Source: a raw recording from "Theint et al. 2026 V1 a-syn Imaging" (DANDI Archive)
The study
Lewy body dementias involve alpha-synuclein aggregates in cortical neurons and impaired visual perception. Thy1-jRGECO1a mice received alpha-synuclein pre-formed fibrils, which seed aggregates, or a control solution in primary visual cortex (V1), and were imaged awake through a cranial window over the following months. The authors ask how the pathology affects spontaneous and visually evoked activity.

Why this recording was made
It is one of many, here spontaneous activity of an awake, head-fixed mouse before a black screen, 6 months after injection, in upper layers of V1. The file does not say which injection the mouse got. jRGECO1a brightens in neurons and their processes when they fire; it does not report aggregates. Left: fluorescence. Right: the same field as dF/F over each pixel's 30th percentile, black 0% to white +88%; faint flickering grain is photon noise. The 59.6 s clip has 150 frames, 0.4 s apart, each averaging 4 raw frames (10 Hz), so fast events are blurred. It is an excerpt (raw frames 213-812 of 3000), rigidly aligned and smoothed; motion in depth and bleaching are uncorrected. Pixels are 1.1 µm; each panel is roughly 400 µm wide. No stimulus events are listed.

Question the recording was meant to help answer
How active are V1 neurons without patterned visual stimulation, and how is that activity distributed across cells and time?

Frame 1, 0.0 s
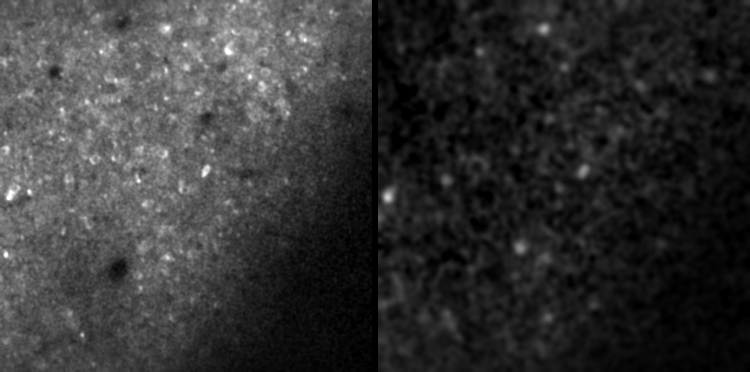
This is a thin optical slice through upper-layer V1 of an awake mouse, where excitatory neurons expressing jRGECO1a lie in a dense felt of dendrites and axons, the neuropil. When a neuron fires, calcium enters through voltage-gated channels and the indicator brightens, then fades as calcium is cleared; in V1 of anaesthetised Thy1-jRGECO1a mice the half-decay was only about 0.11-0.18 s (PMC6181368). A cell that stops firing can therefore look quiet one or two frames later, and one that stays bright for longer is probably still firing. Without patterned visual input, firing is driven by recurrent cortical circuits, thalamic input and brain state such as arousal or movement. The recording asks how much of this internally generated activity exists and whether cells share it, in a cortex that may or may not carry seeded alpha-synuclein.

At this moment the network is in a sparse state: only a handful of compact sites, the strongest at the field's left edge, stand above their own baselines, while most of the neuropil shows no strong local signal. These sites could be somata or thick dendrites cut across. A faint ring suggests a soma with indicator in its cytoplasm and little in its nucleus. Dark round gaps in the fluorescence are probably blood vessels. The dim corner is poorly lit or shadowed tissue, so its apparent silence cannot be read as inactivity.

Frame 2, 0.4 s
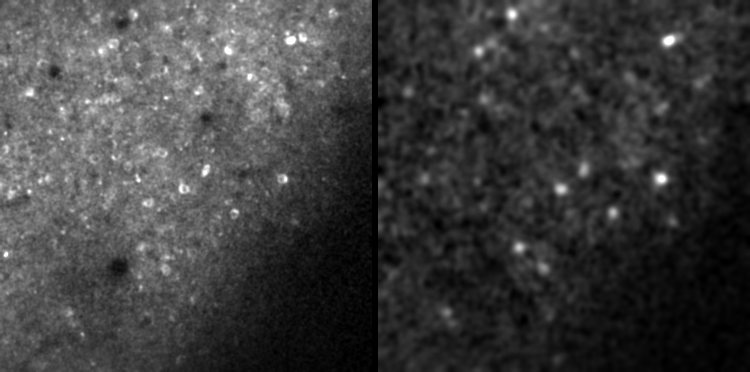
The network swings from sparse to broad engagement within 0.4 s. About sixteen scattered sites now stand clearly above the field, against five before, and the neuropil rises by roughly 8% across the lit tissue. In raw fluorescence some of the new sites are rings around a dim centre, which identifies them as somata with the indicator excluded from the nucleus. If they fired, a short spike burst probably let calcium in. Near-simultaneous onsets in separated cells, with the neuropil rising around them, suggest shared recurrent or arousal-related drive.

The resting tissue structure also shifts a little between these two frames, so movement in depth may add to the turnover. It is not needed to explain the left-edge site, which is nearly back to baseline: the indicator's fast decay allows that within 0.4 s. The dark vessel-like streak beside it is present in both frames. Two sites near the middle stay raised, fitting continued firing.

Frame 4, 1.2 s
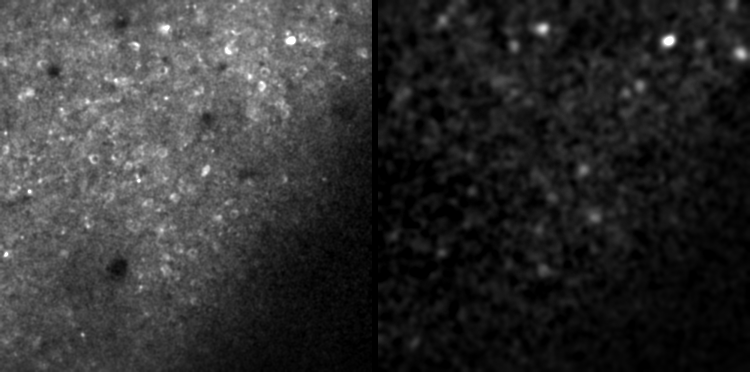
The broad engagement of 0.4 s subsides: the neuropil falls by about 9% by 1.2 s and the set of bright neurons turns over again. One soma toward the upper right stays strongly raised throughout, which the fast indicator allows only if it keeps firing; its lasting signal in one place makes it the most convincing active cell so far. An elongated cell near the middle also stays raised but weaker, so it too is probably still firing. A site at the right edge rises at 0.8 s and remains bright, while another near the top, raised at 0.0 s and weaker at 0.4 s, peaks at 1.2 s. Cells therefore enter and leave the episode at their own times rather than in one synchronous burst.

Several ring-shaped somata in the middle fade, as expected when calcium is pumped out. A left-side site peaks at 0.8 s and is almost gone 0.4 s later, a fall that ended firing and indicator decay can explain. The resting structure matches between these frames, so movement in depth is not needed for this turnover.

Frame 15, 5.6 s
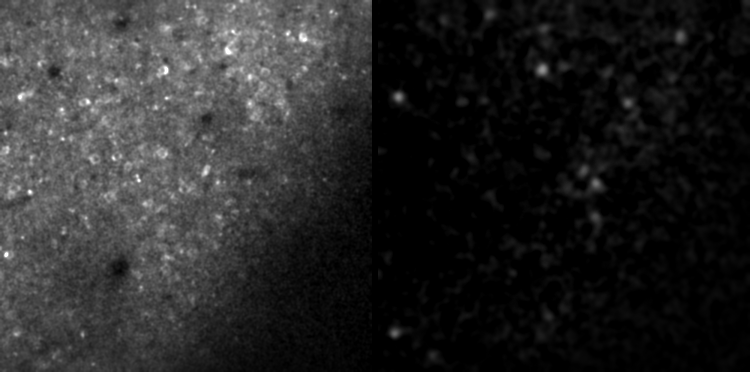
The network stays sparse, with activity passing among small groups of cells rather than spreading into a sustained surge. At 2.8 s several mid-field sites and the surrounding neuropil rise together modestly, and most of the sites subside by 3.2 s, perhaps reflecting brief, weak shared input; at 3.6 s a bright upper-centre soma flares instead. On the left, two structures about 10 µm apart brighten repeatedly: both at 2.8 s, mainly one at 4.0 s, and mainly its neighbour at 4.8 s, which fades but remains raised at 5.6 s. They are probably neighbouring cells or processes with partly independent calcium signals.

The elongated middle cell also brightens intermittently, most clearly at 2.8 s and 4.4-4.8 s, suggesting recurring bursts. The upper-right soma I called most convincing has lost its signal by 2.0 s, so its sustained firing lasted little more than a second; a separate cell beside it is raised from 4.8 s. A far lower-left cell flares at 5.2 s. By 5.6 s the neuropil signal drops by about 9% in one step, especially on the left. The tissue's resting structure and its steady bright puncta do not change with it, so reduced synaptic and axonal activity explains the loss better than movement in depth.

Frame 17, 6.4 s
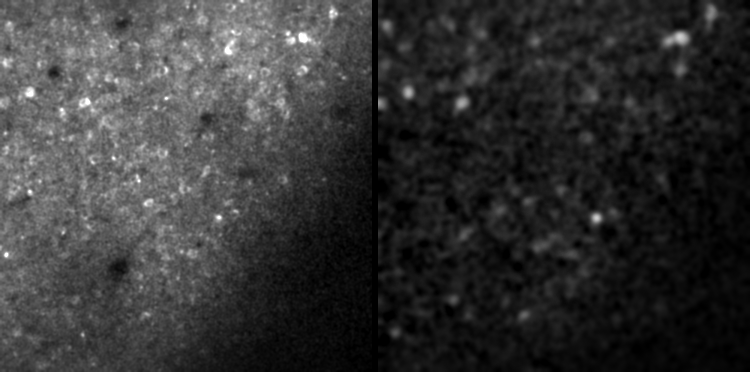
The network shifts toward broader engagement, as the neuropil recovers from its dip by about 12% between 5.6 and 6.4 s while a few new sites stand out strongly. Shared synaptic and axonal activity has probably increased, perhaps with a change in arousal, which this recording does not report.

Individual cells still follow different courses. A left-side cell and a site just below the field's centre build from faint signals to their brightest at 6.4 s, as expected if repeated spikes add calcium faster than it is cleared. Two adjacent structures at the upper right brighten together at the last step. Meanwhile the elongated middle cell drops out by 6.0 s, and a bright site in the upper left-centre fades over both steps. The leftmost pair again exchanges dominance.

Several mid-field somatic rings look less distinct at 6.4 s, but the resting structure is otherwise unchanged. The rising neuropil around them lowers their contrast, so this loss is weak evidence for movement in depth.

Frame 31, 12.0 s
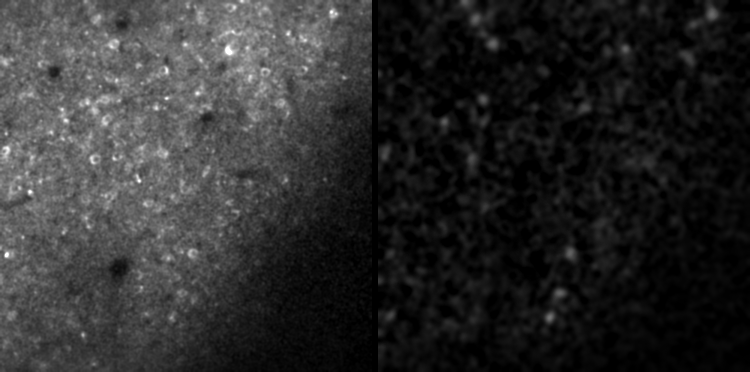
The network alternates between quiet and weakly shared activity, and the broader engagement of 6.4-6.8 s proves brief. By 7.2 s the neuropil has fallen by about 5% and the cells that peaked are no longer prominent, while two other mid-field sites are raised. An upper-left soma then stays raised from 7.6 to 8.8 s, which implies repeated firing. The neuropil returns in short pulses at 9.2, 10.0 and 11.2 s, with many scattered cells modestly raised at 10.0 s, and falls back between them. One patch at the upper right-centre looks diffusely raised in several of these frames, perhaps a local tangle of active dendrites and axons.

Cells join at different times. A lower-left cell rises at 10.8 s, peaks at 11.2 s and falls to a third within 0.4 s, as expected if a burst ends and calcium is cleared. A ring-shaped soma below the centre is raised at 10.0 s, strongest at 11.6 s and still weakly raised at 12.0 s.

By 12.0 s the neuropil drops again. The resting structure holds steady, so these field-wide pulses are better explained by changing synaptic and axonal activity than by depth motion.

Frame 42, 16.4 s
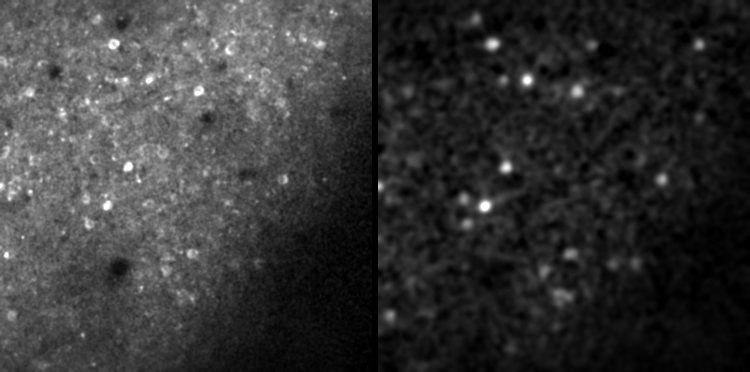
The network moves from a brief burst in a few cells, through a lull of about two seconds, to the broadest group activation since the opening moments of the clip. At 12.8 s two neighbouring mid-field somata and separate cells to the right and upper right are bright, but most have faded by 13.6 s, as expected if short spike bursts end and calcium is cleared. A lower-left cell is strongest only then, so participation is staggered.

Few cells stand out from 14.4 to 15.6 s. The neuropil rises by about 6% at 15.6 s, a far-left soma and an upper-right cell fire at 16.0 s, and by 16.4 s about sixteen scattered somata are raised, several strongly. Recruitment therefore builds over about 0.8 s, as shared recurrent or arousal-related input could produce. Some had signalled earlier: the right-hand cell at 12.8 s, a left-centre cell weakly at 13.6 s. The latter now has a faint line beside it, perhaps its dendrite.

A small depth shift may alter the exact count, because the resting structure changes slightly at 15.6 s and a vessel-like streak on the left loses about half its contrast at 16.4 s.

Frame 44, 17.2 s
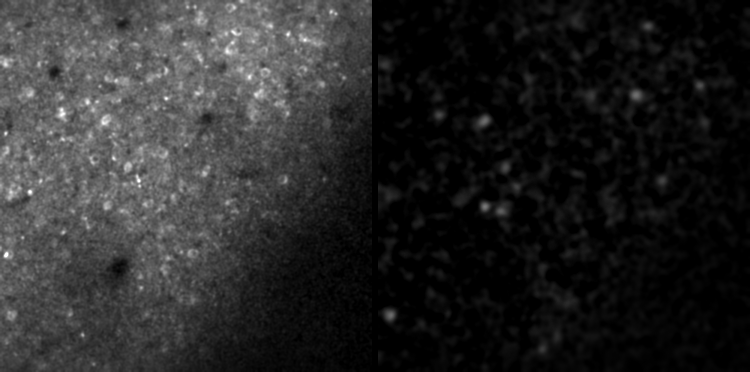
The group activation of 16.4 s is already ending, and the network falls back toward its sparse state within 0.8 s, from about sixteen raised cells to four. The brightest left-centre cell, another above it and the right-hand cell weaken in place over two steps. The left-centre cell falls more slowly than the indicator decays, so its firing probably tapered rather than stopping at once. The faint dendrite-like line beside it is no longer distinct by 16.8 s.

Recruitment is still staggered during the decline. One left-side soma is newly bright at 16.8 s and leaves only a faint remnant at 17.2 s, when a different ring-shaped neighbour rises; the lower-left cell weakens, then recovers. These cells may be firing late in the same episode or independently.

The neuropil drops by about 10% by 17.2 s, probably as shared synaptic input wanes. One strongly raised upper-left soma is near baseline by 16.8 s, a fall that jRGECO1a's fast decay in Thy1 mice allows if firing simply stopped. The resting structure does not change over these steps, so depth motion is not needed to explain the collapse.

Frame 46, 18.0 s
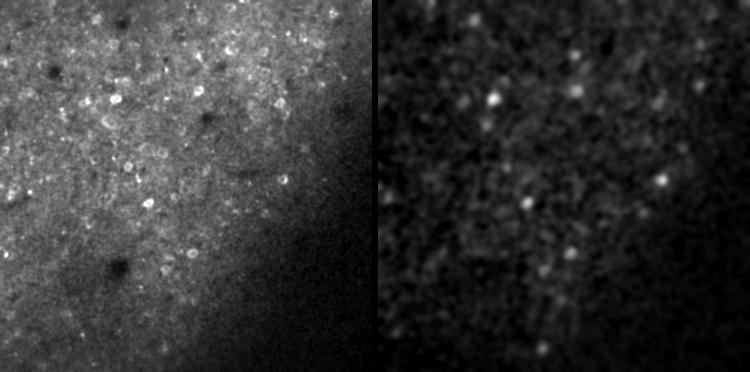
The network re-engages almost at once, so the collapse at 17.2 s was a brief dip rather than a lasting return to quiet. The neuropil rises by about 11% over both steps as scattered somata brighten in turn. A left-centre soma and a left-edge structure flare at 17.6 s and are weak by 18.0 s, a fall that ended bursts and the fast indicator explain. An upper-left soma, barely raised at 17.6 s, then becomes strong, as does the right-hand cell, a repeat participant from 12.8 and 16.4 s. A cell left of centre and a ring-shaped soma below it are raised at both 17.6 and 18.0 s, as expected if spike bursts keep renewing their calcium.

This staggered recruitment suggests shared drive, perhaps recurrent or arousal-related, that different cells answer at different moments. The resting structure is unchanged and the left vessel-like streak stays visible, which favours real activity. The left-centre soma turns from a filled disc into a ring as it dims, which fading alone can produce once it no longer saturates the picture.

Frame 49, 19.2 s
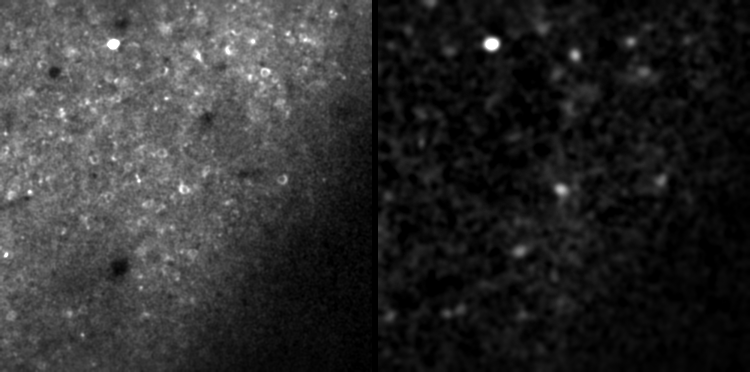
The network reaches one of its strongest shared engagements at 18.4 s and then contracts. At 18.4 s the neuropil stands about 10% above its slow trend with thirteen sites raised; by 19.2 s it has lost about 9% and a few independently active cells remain, led by one upper-left soma. That soma, already raised at 16.4 s, switches on strongly by 18.4 s and stays the brightest cell through 19.2 s while the neuropil falls around it. With so fast an indicator, this needs continued or repeated bursts. Its true amplitude and somatic ring are hidden at the display ceiling.

Other cells take turns. The right-hand cell, active since 18.0 s, fades stepwise in place as its firing wanes. A mid-field soma rises at 18.8 s and remains raised, while a nearby one is raised only at 18.8 s.

An upper-centre soma peaks at 18.4 s and falls to a third within 0.4 s, just as another cell about 40 µm above it brightens. The resting structure is steady, so this looks like one cell falling silent as another fires, not a shift of the focal plane.

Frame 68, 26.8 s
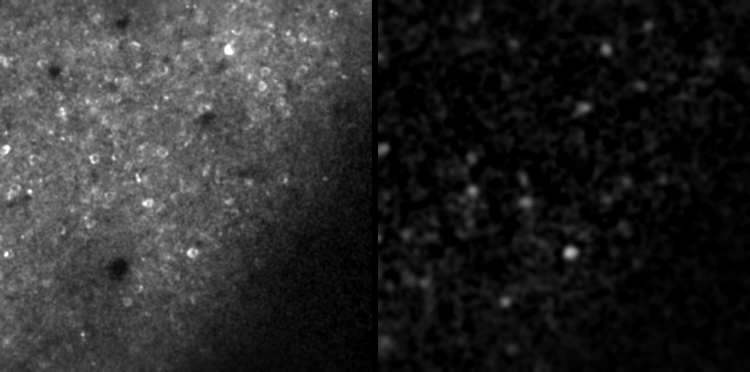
The network falls into a lull, is interrupted by a strong burst in a few cells at 22.0 s, and then returns to cells that signal mostly alone. The intense upper-left soma weakens through 20.0 s and is near baseline by 20.4 s, but it returns to the display ceiling at 22.0 s and stays intense until 22.8 s. It is joined at 22.0 s by a left-side soma and a soma below the centre as the neuropil rises by about 6%. One cell's repeated bursts in the same place, now within a shared rise, make real spiking the best explanation. A left-centre cell flares only at 22.8 s, late in the episode.

The lower-left neuropil stays diffusely raised into 23.6 s after most of these somata have faded, perhaps synaptic or axonal activity that recruits little local spiking; by 24.4 s it has gone. From then on different cells take turns: an upper-right and a lower cell at 25.2 s, a left-centre soma from 25.6 s, still weakly raised at 26.8 s, and a soma below the centre that is brightest at 26.8 s. The right-hand cell, a repeat participant, is raised at 20.4 s and weakly from 25.6 s.

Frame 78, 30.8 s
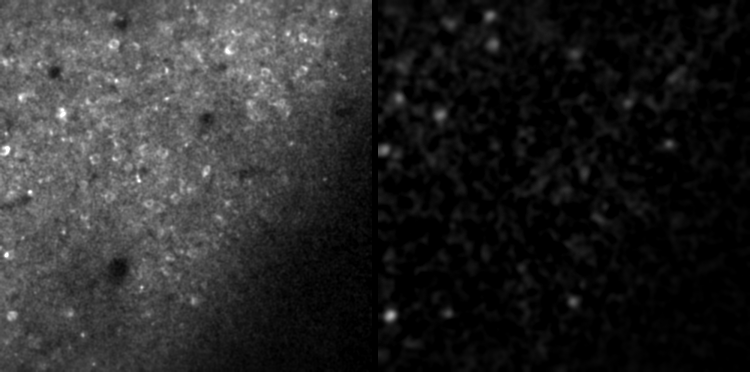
The network returns to sparse, shifting activity: the small group at 26.8 s proves brief, and only one short, weak rise in shared engagement follows. A left-side soma flares at 27.2 s, while the bright soma below the centre and most of its companions are near baseline by 27.6 s, and the neuropil falls with them.

A different lower cell follows the clearest course. It is weak at 27.6 s, stronger at 28.0 s, brightest at 28.8 s, weaker at 29.2 s and faint in place by 29.6 s, as expected if repeated spikes add calcium that is then pumped out. At its peak the neuropil also rises and cells at the right and upper left join, suggesting weak shared input.

Other cells fire after the neuropil has turned down. The upper-centre soma flares at 29.2 s, two neighbouring upper-right cells at 29.6 s, and two lower-left cells at 30.4 s, one of which is still raised as it fades at 30.8 s. One of the upper-right pair had also signalled alone at 27.6 s. The resting structure changes slightly near 28.0 and 30.0 s, so depth motion could contribute to part of this turnover, but participation clearly continues to rotate.

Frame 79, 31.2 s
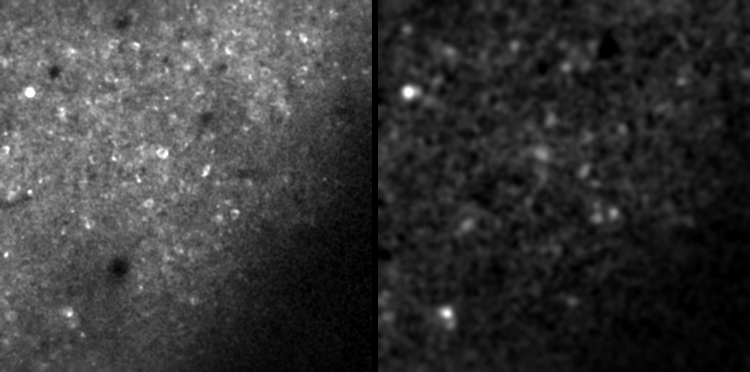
The network swings abruptly into its largest shared rise over recent trend so far: the neuropil gains about 12% across most of the illuminated field within 0.4 s as the active set turns over. One far-left soma goes from near baseline to the display ceiling, as a strong spike burst would produce. A lower-left cell, faintly raised at 30.8 s, strengthens in place, consistent with further spikes adding calcium. A mid-field soma brightens more modestly, with a faint line running from it that may be its dendrite, and a pair of cells below the centre also rises.

Part of this turnover is probably movement of the tissue, because the resting structure changes more here than at any other step so far. The persistently bright upper-centre soma dims below its own baseline but remains visible as a crescent. Movement alone is unlikely to lift the whole neuropil, since the steady bright puncta do not brighten with it. The upper-left cells and the other lower-left cell raised at 30.8 s lose their signal quickly, as the fast indicator allows. Even so, the far-left flare needs to persist or recur in place before it can safely be taken as firing.

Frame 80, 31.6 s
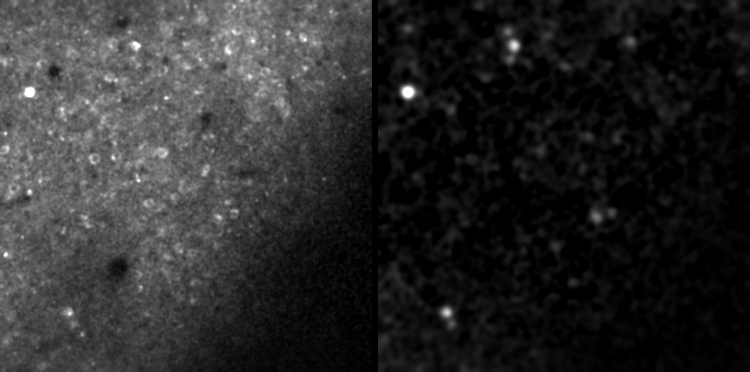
The network drops back to a few strongly active cells as the shared rise of 31.2 s ends within 0.4 s, the neuropil losing about 9%. The intense far-left soma stays at the display ceiling while the neuropil falls around it, so the persistence I asked for is partly met. Because the indicator would otherwise have largely faded, a repeated or continuing spike burst now looks more likely. The lower-left cell and the pair below the centre also remain raised but slightly weaker, so their firing probably tapers. An upper cell, faintly raised before, brightens strongly in place, so it is probably firing as the others wane.

The mid-field soma fades to a ring, and its dendrite-like line is lost. The upper-centre soma is still as dim as at 31.2 s, and the resting structure has not returned to how it looked at 30.8 s. The tissue shift at 31.2 s therefore persists, so a reversal of that shift does not explain the neuropil's fall; a brief surge of synaptic and axonal activity fits better.

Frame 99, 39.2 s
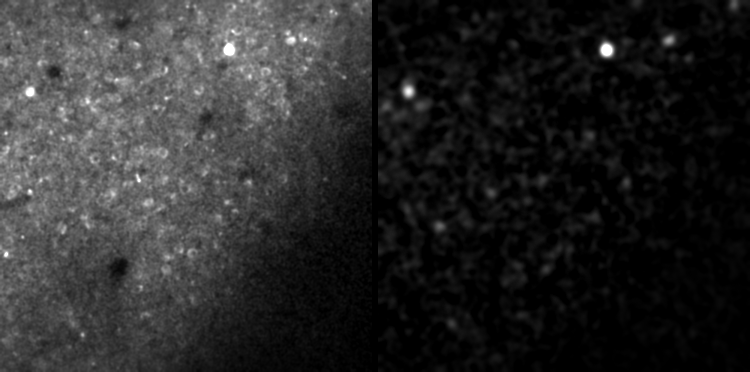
Activity concentrates in a few cells that fire repeatedly, while most of the network stays sparse. The intense far-left soma is lost by 32.4 s, fires again at 33.6-34.0 s, then holds the display ceiling from 34.8 to 36.4 s. It dips at 37.2 s and flares again at 38.0 and 39.2 s. Two seconds at the ceiling far outlast the indicator's decay, and repeated returns to one place favour recurrent spike bursts, although a small tissue shift could have contributed to the gap near 32.8 s.

The persistently bright upper-centre soma follows a separate course: strong at 33.2 s, at the ceiling at 36.8 s, weaker at 38.0 s and intense again from 38.4 to 39.2 s. A close neighbour about 23 µm away brightens with it at 36.4-36.8 s only, so the two probably share some input without always firing together.

The lower-left cell and the pair below the centre have faded by 32.8 s, and other cells signal briefly. The neuropil rises modestly at 36.0-36.4 s, with several weakly raised sites, and less at 38.0 and 39.2 s. The strong bursts mostly continue regardless of these swings, so they are probably driven by cell-specific input or excitability rather than a network surge.

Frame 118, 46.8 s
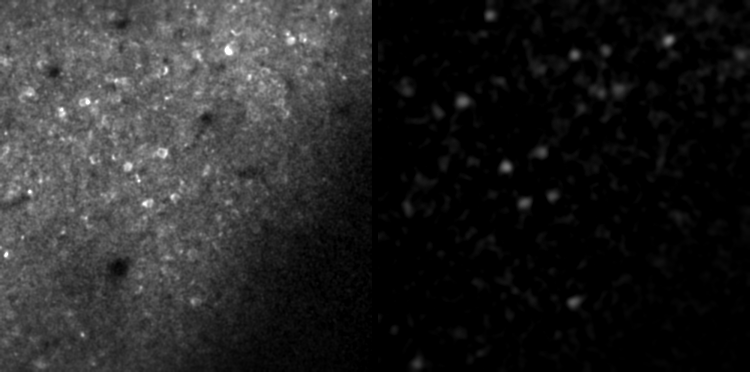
The network passes from strong firing in a few cells, through a lull, to scattered brief recruitment. The far-left soma is at the ceiling at 40.0 s, then declines in place to baseline by 41.6 s. That is slower than the indicator's own decay, so its firing probably tapers off. The upper-centre soma is near baseline at 40.4 s, when a cell about 45 µm away flares, then is back at the ceiling from 41.2 to 42.0 s as three mid-field cells brighten. Renewed firing would explain its return.

By 43.2 s these cells are quiet, and at 44.0-44.4 s the neuropil is lowest, with a different upper-centre soma clearly active. The neuropil then rebounds by about 12% at 44.8 s, with only modestly raised cells, the far-left soma among them. The upper-centre soma fires again at 45.6 s alongside a stronger cell farther right. As both fade, a neighbour of that right-hand cell takes over at 46.0-46.4 s, so nearby cells fire in sequence here. About a dozen scattered somata are then modestly raised at 46.8 s while the neuropil falls, suggesting weak recruitment of cells without a matching neuropil surge.

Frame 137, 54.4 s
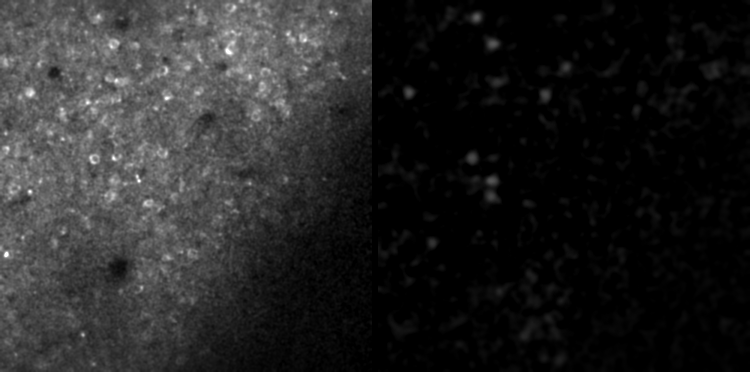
The network moves from a lull, through scattered engagement, to strong firing in one cell and then a sharp field-wide quieting. The recruitment at 46.8 s was brief: by 48.0 s almost all those somata are near baseline. The persistently bright upper-centre soma instead builds from 47.6 s to the display ceiling at 48.4-48.8 s and fades in place by 49.2 s, as expected when a prolonged burst ends; it fires again at 50.0 and 50.8 s.

The neuropil rises by only about 5% around 50.8 s, and little more at 52.0-52.8 s, while largely different upper and left cells are active at the two times. Shared recurrent or arousal-related input may raise excitability without recruiting a fixed group. The far-left soma is faint at 49.2 s, strong at 50.4-50.8 s, near baseline at 52.0 s, at the display ceiling at 53.2-53.6 s and near baseline at 54.0 s. Repeated spike bursts would explain this.

Between 53.2 and 54.0 s the neuropil loses about 12%, reaching its lowest level so far, and it recovers most of this by 54.4 s, when several somata are modestly raised. The resting structure stays steady, so a brief withdrawal of synaptic and axonal activity is more likely than a depth shift.

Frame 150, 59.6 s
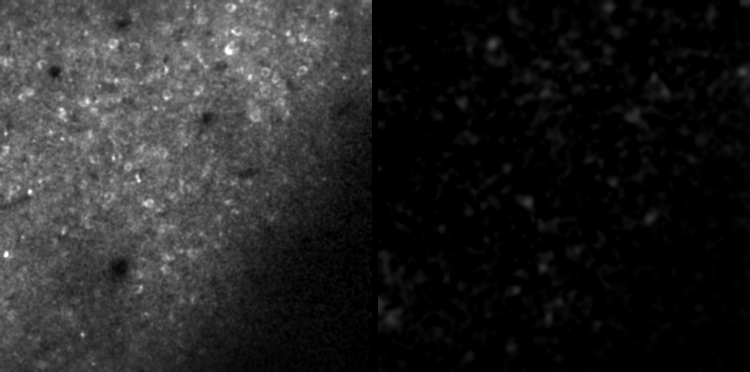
The network ends as it has behaved throughout: brief episodes of shared engagement alternate with near-quiet, and different cells join each one. At 55.2 s the neuropil is low and only a few somata are raised. At 56.0 s it rises by about 9% while a small upper-central group brightens. That group is near baseline by 56.8 s, when the persistently bright upper-centre soma becomes weakly active instead. A second episode at 58.0 s is confined mostly to the upper half and recruits about ten somata weakly, including an adjacent upper-right pair. A mid-field pair raised at 54.4 s also returns, so some neighbours may share input.

At 58.4 s the neuropil has fallen by about 10%, by 58.8 s almost everything is quiet except one weakly raised upper-right cell, and at 59.6 s only faint, scattered signals return. The indicator's fast decay allows so quick a fall, and the resting structure does not change with it, so waning activity explains it better than depth motion. A slow loss of baseline fluorescence over the minute also makes the ending look quieter against the fixed baseline.

Spontaneous firing here therefore looks sparse, intermittent and unevenly shared. With no injection identity or control comparison, none of it can be attributed to alpha-synuclein.

